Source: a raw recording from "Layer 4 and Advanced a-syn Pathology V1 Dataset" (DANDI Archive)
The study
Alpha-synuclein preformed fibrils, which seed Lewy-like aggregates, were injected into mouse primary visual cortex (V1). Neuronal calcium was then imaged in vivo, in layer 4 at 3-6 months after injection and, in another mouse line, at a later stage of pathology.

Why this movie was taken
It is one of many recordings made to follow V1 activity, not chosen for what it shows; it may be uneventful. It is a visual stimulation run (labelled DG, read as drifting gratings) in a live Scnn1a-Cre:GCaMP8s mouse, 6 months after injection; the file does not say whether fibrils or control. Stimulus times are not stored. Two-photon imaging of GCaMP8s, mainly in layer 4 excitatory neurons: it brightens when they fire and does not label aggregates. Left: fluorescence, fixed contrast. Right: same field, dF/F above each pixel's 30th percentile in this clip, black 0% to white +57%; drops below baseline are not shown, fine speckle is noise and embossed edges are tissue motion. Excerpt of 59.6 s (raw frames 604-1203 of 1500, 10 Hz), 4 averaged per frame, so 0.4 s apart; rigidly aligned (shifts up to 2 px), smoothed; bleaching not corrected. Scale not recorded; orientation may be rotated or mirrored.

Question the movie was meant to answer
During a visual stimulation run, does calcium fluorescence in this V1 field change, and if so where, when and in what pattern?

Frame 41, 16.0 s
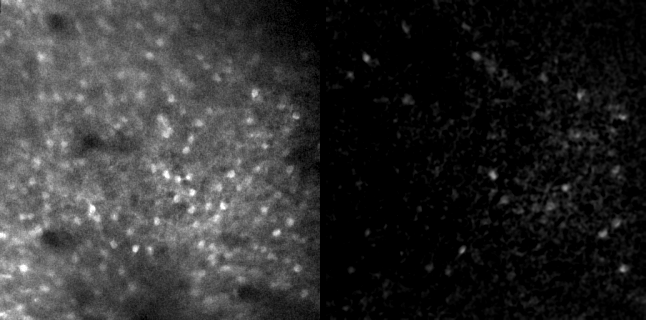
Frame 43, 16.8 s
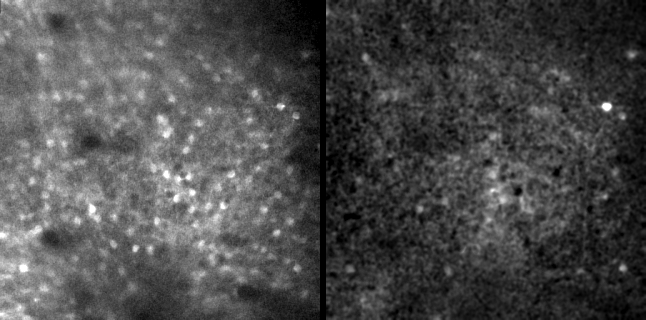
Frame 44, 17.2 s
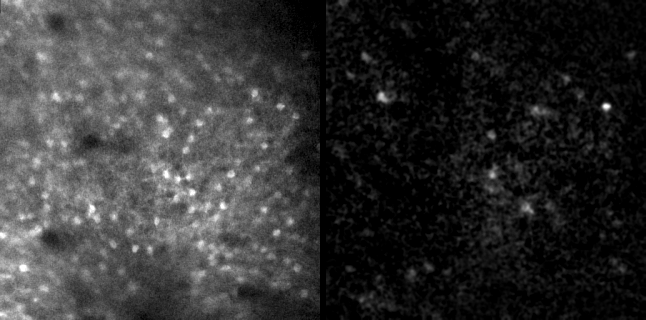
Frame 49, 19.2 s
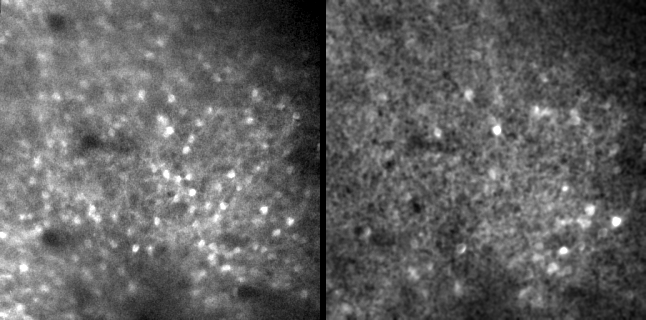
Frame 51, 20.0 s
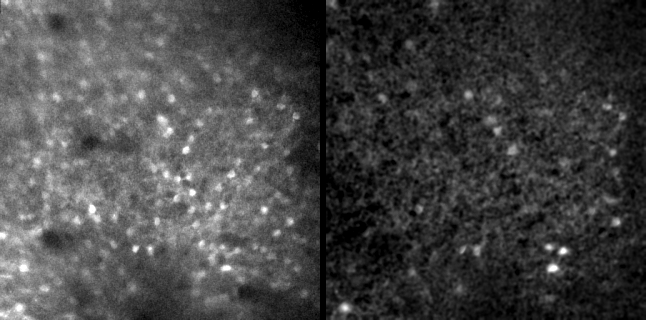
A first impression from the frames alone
The same neuron is dark in the opposite half of its cycle, while surrounding neuropil is raised. Seen in frames: the soma stands out as dark at 19.2, 23.6, 27.6, 35.2-35.6, 47.6, 50.8, 54.4-54.8 and 59.6 s, with a less clear dark patch at 15.2 s. Folded at 4 s, these times all fall about 2.4-3.6 s into the cycle, whereas its activity falls mainly at 0-1.6 s. The notes say it falls below its own baseline around 50.8-51.2 s. Inference: it may be silenced or suppressed in the stimulus phase that drives the rest of the field, then fire in the other phase, like an OFF, offset or rebound response. Simple silence is enough for the dark appearance; active inhibition is a guess. Some shared rises, such as 16.8, 24.4 and 40.8 s, include this cell, so it is not a strict inverse of neuropil.

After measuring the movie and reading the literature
One V1 neuron brightens late in every cycle
In one mouse's visual cortex, one neuron brightens in all 15 cycles of a 4-second rhythm, about a second after most of its neighbours, and looks dark while they light up; fading of its own calcium signal in a brightening background can explain much of this, and active silencing is neither shown nor excluded.

Three tests cannot be run here: alignment to stimulus onset and offset, comparison with a blank-screen resting level, and voltage or spike recording. What follows concerns timing, not mechanism.

The neuron's timing is real. It brightens in 15 of 15 cycles of a 4 s rhythm, with the highest 4 s power of 274 somata and the same phase in both halves of the clip. It is late rather than exactly opposite. Most rhythmic cells, 58 of 96, peak at 3.2-4.0 s of the fold; this one peaks near 0.86 s, about 1.3 s afterwards, with four others between 0.7 and 1.2 s.

In all 11 dark frames tested, soma dF/F lies below its ring. The darkness is partly contrast: in frames 49 and 150 the soma is above its own median, and other somata look dark too. Yet from 1.6-2.0 to 3.2-3.6 s the raw soma falls 4.6% in 12 of 15 cycles while the ring gains 6.9%. That raw result is moderate. It is the lowest of 274 but only t=-3.0, and the few never-clipped pixels, which are dimmer, do not confirm it (8 of 15, p=0.72). Motion and focus do not explain it: shifts are small and neighbours brighten.

Suppression is open. A single exponential describes the decline, and other cells here decay with a median of 0.85 s. In raw signal an extra downward step includes zero at every decay tried. After neuropil subtraction by 0.5 or 0.7, the step excludes zero at 0.56 and 0.87 s and is borderline or absent at slower decays. Fits from 1.2 s onward want a slower decay than most cells show, and two other late cells lack the step. These points favour suppression. Against it, larger field rises do not bring larger drops. I put decay plus contrast at 65% and suppression at 27%.

A similar cell appears in the one other movie with the rhythm (1 of 262, raw t=-3.7). None appears in the third stimulated mouse (0 of 277) or in three spontaneous runs (0 of 820).

The display exaggerates the dark look and clipping flattens the peaks, but neither creates the late phase. Aliasing from 0.4 s averaging is unlikely but was not tested on raw frames.

The record reports nothing on this, and no source paper was found. The nearest paper opened describes late rebound activity in layer 2/3 after brief flashes. What remains is one well-timed cell, of a kind already known, in a mouse whose treatment is unrecorded.

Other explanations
(a) Active suppression, or loss of tonic firing, while the field is driven (about 27%). For: corrected step at decays typical of this movie, absent in two late-group cells; slow fitted decay. Against: raw step includes zero, vanishes with slower decay, no scaling with field rise. No resting level to test against.

(b) Mostly display/neuropil contrast with a flat soma (about 5%). For: soma near or above its median in several dark frames; unclipped pixels fall only 1.4% (8 of 15). Against: full-soma raw fall in 12 of 15 cycles, and clipping hides part of the earlier, brighter level. As a contributor it is certain.

(c) Motion or focus shift (about 1%). Local shift at most 0.45 px, no useful phase dependence, a tracked soma gives the same fold, neighbours brighten instead.

(d) Haemodynamic shadowing (about 2%), as in PMC7092962. Nearby neuropil and somata brighten.

(e) Chance locking (under 1%). 15 of 15 cycles, highest power of 274, no such cell at wrong periods in raw signal or in spontaneous runs.

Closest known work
Nearest opened: PMC4537103 (passages). Mouse V1 whole-cell and two-photon calcium; late rebound activity after a brief grating flash, set apart from the shorter, well-known OFF response. Same: late activity in V1. Differs: L2/3, brief flashes every 10 s, the same neurons respond early and late. Left as new: only one Scnn1a-Cre GCaMP8s example (plus one similar cell in another mouse), in a run with unrecorded stimulus.

PMC7092962 (passages): negative grating dF/F in mouse V1 attributed to vessel shadowing; neuropil factors 0.35-0.72. Differs: no late cell in passages read.

PMC6971207 (passages): Scnn1a-Cre L4 soma responses fall with familiarity while synaptic/neuropil measures rise. Differs: change over days.

PMC5519560 (passages): neuropil follows gratings more reliably than L2/3 somata; explains the raised surround.

PMC5030095 (passages): locomotion effects in L4; no late cell in passages.

PMC10849505 (passages): L2/3 sequence timing; no match in passages.

PMC8643497 (keyword passages): seeded alpha-synuclein cortex; no grating result in passages.

OFF and suppressed-by-contrast V1 cells are established knowledge; no dedicated paper was opened.

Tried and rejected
- 'Only cell of 274 at raw t<-3': withdrawn; in windows without its active decay it is lowest at t=-3.0 but does not pass.
- 'Opposite half of the cycle': narrowed to a lag of about 1.3 s.
- Raw fall in never-clipped pixels: not confirmed, 8 of 15, p=0.72.
- Exponential plus step: inconclusive, depends on neuropil weight and decay time.
- Focus or motion: rejected.
- Negative controls: raw clean; one corrected t<-3 cell at a wrong period (4.4 s) in spontaneous rec_16238788.
- Cycle-by-cycle link of field rise with next peak: none, r=0.04.
- Could processing produce it? dF/F against the 30th percentile with negatives clipped exaggerates darkness, but the late phase survives in the left-panel reconstruction. Left-panel clipping (up to 73% of soma pixels at the peak, 6-11% at 2.8-3.6 s) flattens peaks and should shrink, not create, the fall. Averaging to 0.4 s could alias a faster rhythm near 2.25 or 2.75 Hz to 4 s; slow calcium decay makes this unlikely, but raw 10 Hz frames were not available. Alignment is not the cause. The excerpt covers 15 cycles of a 150 s run; the rest was not seen.

